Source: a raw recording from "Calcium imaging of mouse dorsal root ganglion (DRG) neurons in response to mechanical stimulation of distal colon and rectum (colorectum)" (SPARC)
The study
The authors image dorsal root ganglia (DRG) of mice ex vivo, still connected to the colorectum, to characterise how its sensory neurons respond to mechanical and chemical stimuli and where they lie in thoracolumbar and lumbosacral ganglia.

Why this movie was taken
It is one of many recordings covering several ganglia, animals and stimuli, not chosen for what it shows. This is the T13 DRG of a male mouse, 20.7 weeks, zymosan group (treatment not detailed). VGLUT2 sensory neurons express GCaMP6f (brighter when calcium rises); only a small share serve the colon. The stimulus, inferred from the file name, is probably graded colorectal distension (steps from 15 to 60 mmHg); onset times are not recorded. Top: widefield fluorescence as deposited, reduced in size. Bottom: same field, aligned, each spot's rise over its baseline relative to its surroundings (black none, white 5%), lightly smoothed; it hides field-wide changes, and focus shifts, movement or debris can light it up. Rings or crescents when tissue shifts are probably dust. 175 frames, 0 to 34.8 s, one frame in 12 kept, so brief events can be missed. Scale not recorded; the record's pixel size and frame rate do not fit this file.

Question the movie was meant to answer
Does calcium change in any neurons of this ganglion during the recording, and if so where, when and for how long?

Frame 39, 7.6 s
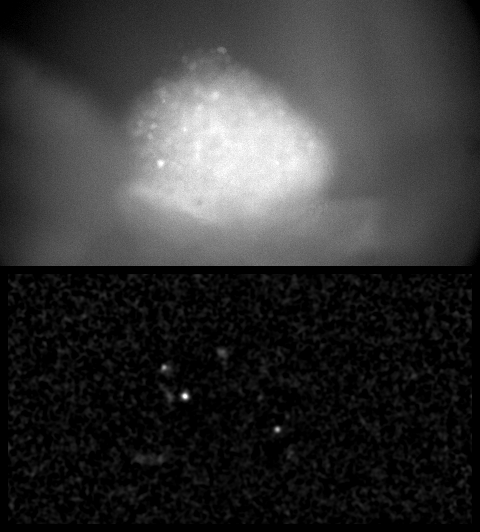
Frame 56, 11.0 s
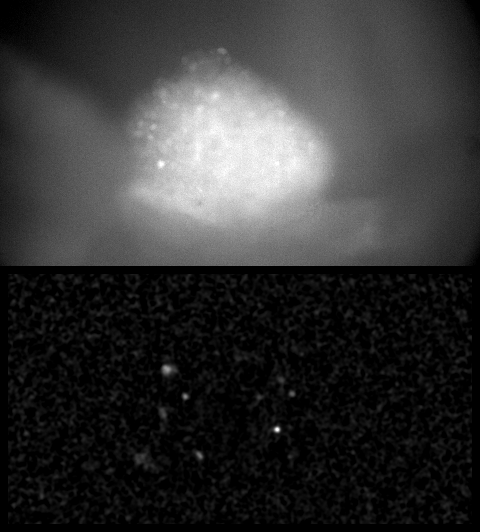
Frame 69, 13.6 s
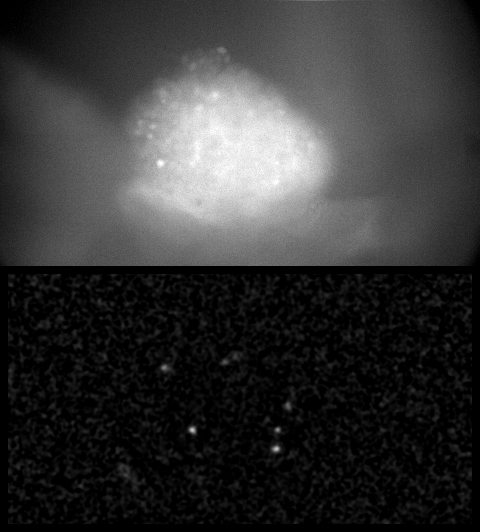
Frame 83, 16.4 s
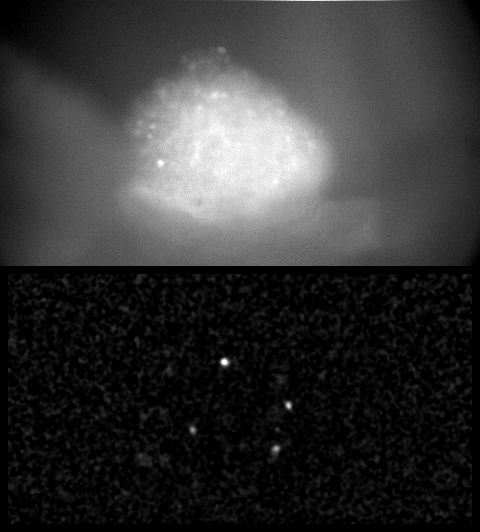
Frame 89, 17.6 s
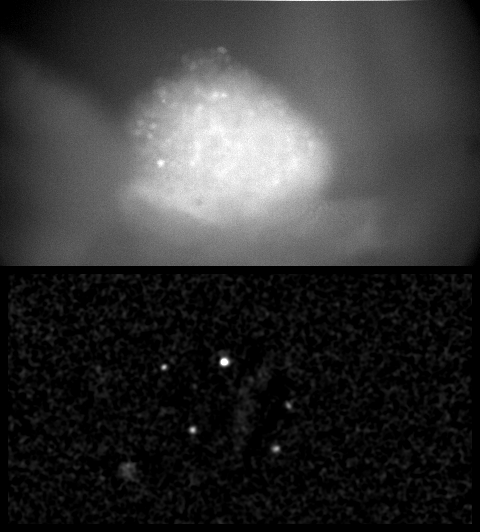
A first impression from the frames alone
One neuron fires in nearly evenly spaced bouts, about every 4 to 6 s. Seen: this compact soma peaks near 8, 13.6, 17.8, 22 and 27 s, with a weak rise near 32.6 s at the same place. The gaps are about 5.6, 4.2, 4.2, 5.0 and 5.6 s, more regular than the bouts of the other cells, and it is quiet before about 6.8 s. Inference: this could be an intrinsic slow burst rhythm, an inflammation-related pacemaker state, or a rhythmic peripheral input such as gut movement or a stepped stimulus. Several peaks (8, 13.6, 27, 32.6 s) follow a tissue shift by roughly 1 to 2 s. The 22 s peak has no such obvious large shift, and the 17.8 s and 27 s rises start before or around their shifts. Six events are few, one is weak, a small extra bump appears near 20.6 s, and absolute seconds depend on an assumed frame rate.

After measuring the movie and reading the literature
A flickering sensory neuron with an unproven rhythm
One sensory nerve cell in a mouse ganglion really did brighten six times, but it stayed raised in between for most of the recording, its spacing fails the test best able to detect a steady beat, and what drove it is undecided.

First, what went against this report's earlier version. I had argued that the first reader missed peaks at 11.4 and 20.6 s. On the side of the soma away from its broad neighbour neither is present, so they may be bleed-through or noise. My surrogate test of interval regularity also proved weak: it found perfectly regular synthetic bouts in only 10-68% of trials. Neither can refute the rhythm.

What is seen: 6 of 6 named events are real in 1 cell at (163,101). Spot position and width are constant across them, the cell moves by 26.5 units against at most 5.7 in eight static spots, and the peaks appear in odd and even frames separately. Processing did contribute to the impression of separate bouts. The rise map removes slow change and cuts near-zero values to black; the raw trace rises at 5 s and stays above its early level until about 31 s. Smoothing alone does not create the main peaks. One frame in 12 was examined, and faster events are untested.

Even spacing is not established. The CV is 0.14 for the chosen times and about 0.22 for the far-side times. The stronger test is autocorrelation: it is about zero at 3-6.4 s, whereas synthetic bouts as regular as claimed passed 0.2 in 36 of 40 trials. Looser bouts passed in only 23 of 40, so a loose rhythm remains possible. The cell shows no such signal in 0 of 3 other movies of the ganglion, of which only the shear movie seems to share its focus.

The tissue is displaced in four plateaus of about 5 s, which I infer are the four 5-s distension steps of the source paper. Activity follows this train better than chance (p = 0.008), but about 0.10 after correction for 12 cells. Only 2 of 4 steps exceed the gap after them, calcium rises a second before the tissue visibly moves, peaks are not step-locked, and one follows the last step. Distension (0.4) and spontaneous firing (0.37) are therefore nearly level; 5 of 11 other cells fire before the first shift. No experiment here tests cause or mechanism, and the claim covers this one cell.

The nearest paper opened, PMC7991386, describes the same preparation and stimulus and classifies responses. Sustained stretch-driven discharge is known in colonic afferent endings (PMC3791392), and spontaneous ganglion activity in inflammation (PMC11017743). What remains new is one irregular ripple pattern, of low interest; the likely step timing is the more useful result.

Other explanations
1. Spontaneous irregular firing (0.37). For: 5 of the 11 other measured cells are active before the first shift; this cell's rise precedes the shift; peaks are not step-locked. Against: quiet before and low just after the step train.
2. Intrinsic pacemaker or inflammation-related rhythm (0.08). For: CV 0.14-0.22 for six events, and the extra peaks that would spoil it are insecure. Against: no autocorrelation peak, no recurrence seen, no comparison tissue.
3. Rhythmic gut movement (0.05). For: colonic pacemaker cells run near 15 per minute, i.e. 4 s (PMC7806270). Against: displacement shows only the step plateaus.
4. Movement or focus artefact for the main peaks (0.05), mixed causes the rest. For: displacement explains 44% of variance; 17.8 s coincides with a shift; after regression the 13.8 s peak is small (3.8). Against: fixed spot shape, the other five keep prominences 6.8-20.2, static spots change at most 5.7 units, and the 17.8 s rise starts near 16.8 s.
5. Bleed-through from the broad neighbour: plausible for the 11.4 s peak only.

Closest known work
NEAREST: PMC7991386 (opened, main passages): same preparation, indicator, ganglia and steps; responses classified, no regular bouts in what was read. What is left as new is one cell's irregular ripple pattern, with no shown cause.
PMC6513768 (opened, keyword passages): same group, lumbosacral ganglia, same steps and classes; searched words found nothing on rhythm or spontaneous firing.
PMC3791392 (opened, passages): maintained stretch of mouse colon evokes continuous calcium transients in rectal afferent endings; endings not somata, constant stretch.
PMC11017743 (opened, passages): spontaneous calcium transients in L4 ganglion neurons in paw inflammation; other organ, in vivo.
PMC7806270 (opened, passages): 15 per minute pacemaker in colonic interstitial cells, not neurons.
PMC12140901 (not opened, abstract opening only): clustered firing in injured ganglia linked to vessel movement; a lead only.

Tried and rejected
Extra peaks at 11.4 and 20.6 s as proof of irregularity: withdrawn, absent on the far side of the soma, although 11.4 s appears in odd and even frames of the fitted trace (2.5-2.7). Phase-randomised interval test: kept but underpowered. My earlier statement that the cell was nearly as bright in gaps 1 and 2 as in the steps: corrected, it was brighter there. Circular-shift p values in a check: replaced by phase-randomised ones, since shifts of a slow trace are few and dependent. By that test (277,163), active before the first step, has p = 0.05 and 4 of 4 steps above the following gap, so on/off agreement is not specific to this cell. Peaks are no nearer to step transitions than chance (1.34 s against 1.11 s). Lyr2_2 as a simultaneous second plane: frame-to-frame intensity correlation -0.04, best trace match r 0.77 at one spot 4 px off, the others 0.43 or less; undecided between different times and different focus. Four searches on rhythm and spontaneous or clustered firing found no slow-rhythm report in colon ganglion neurons; a limited search.

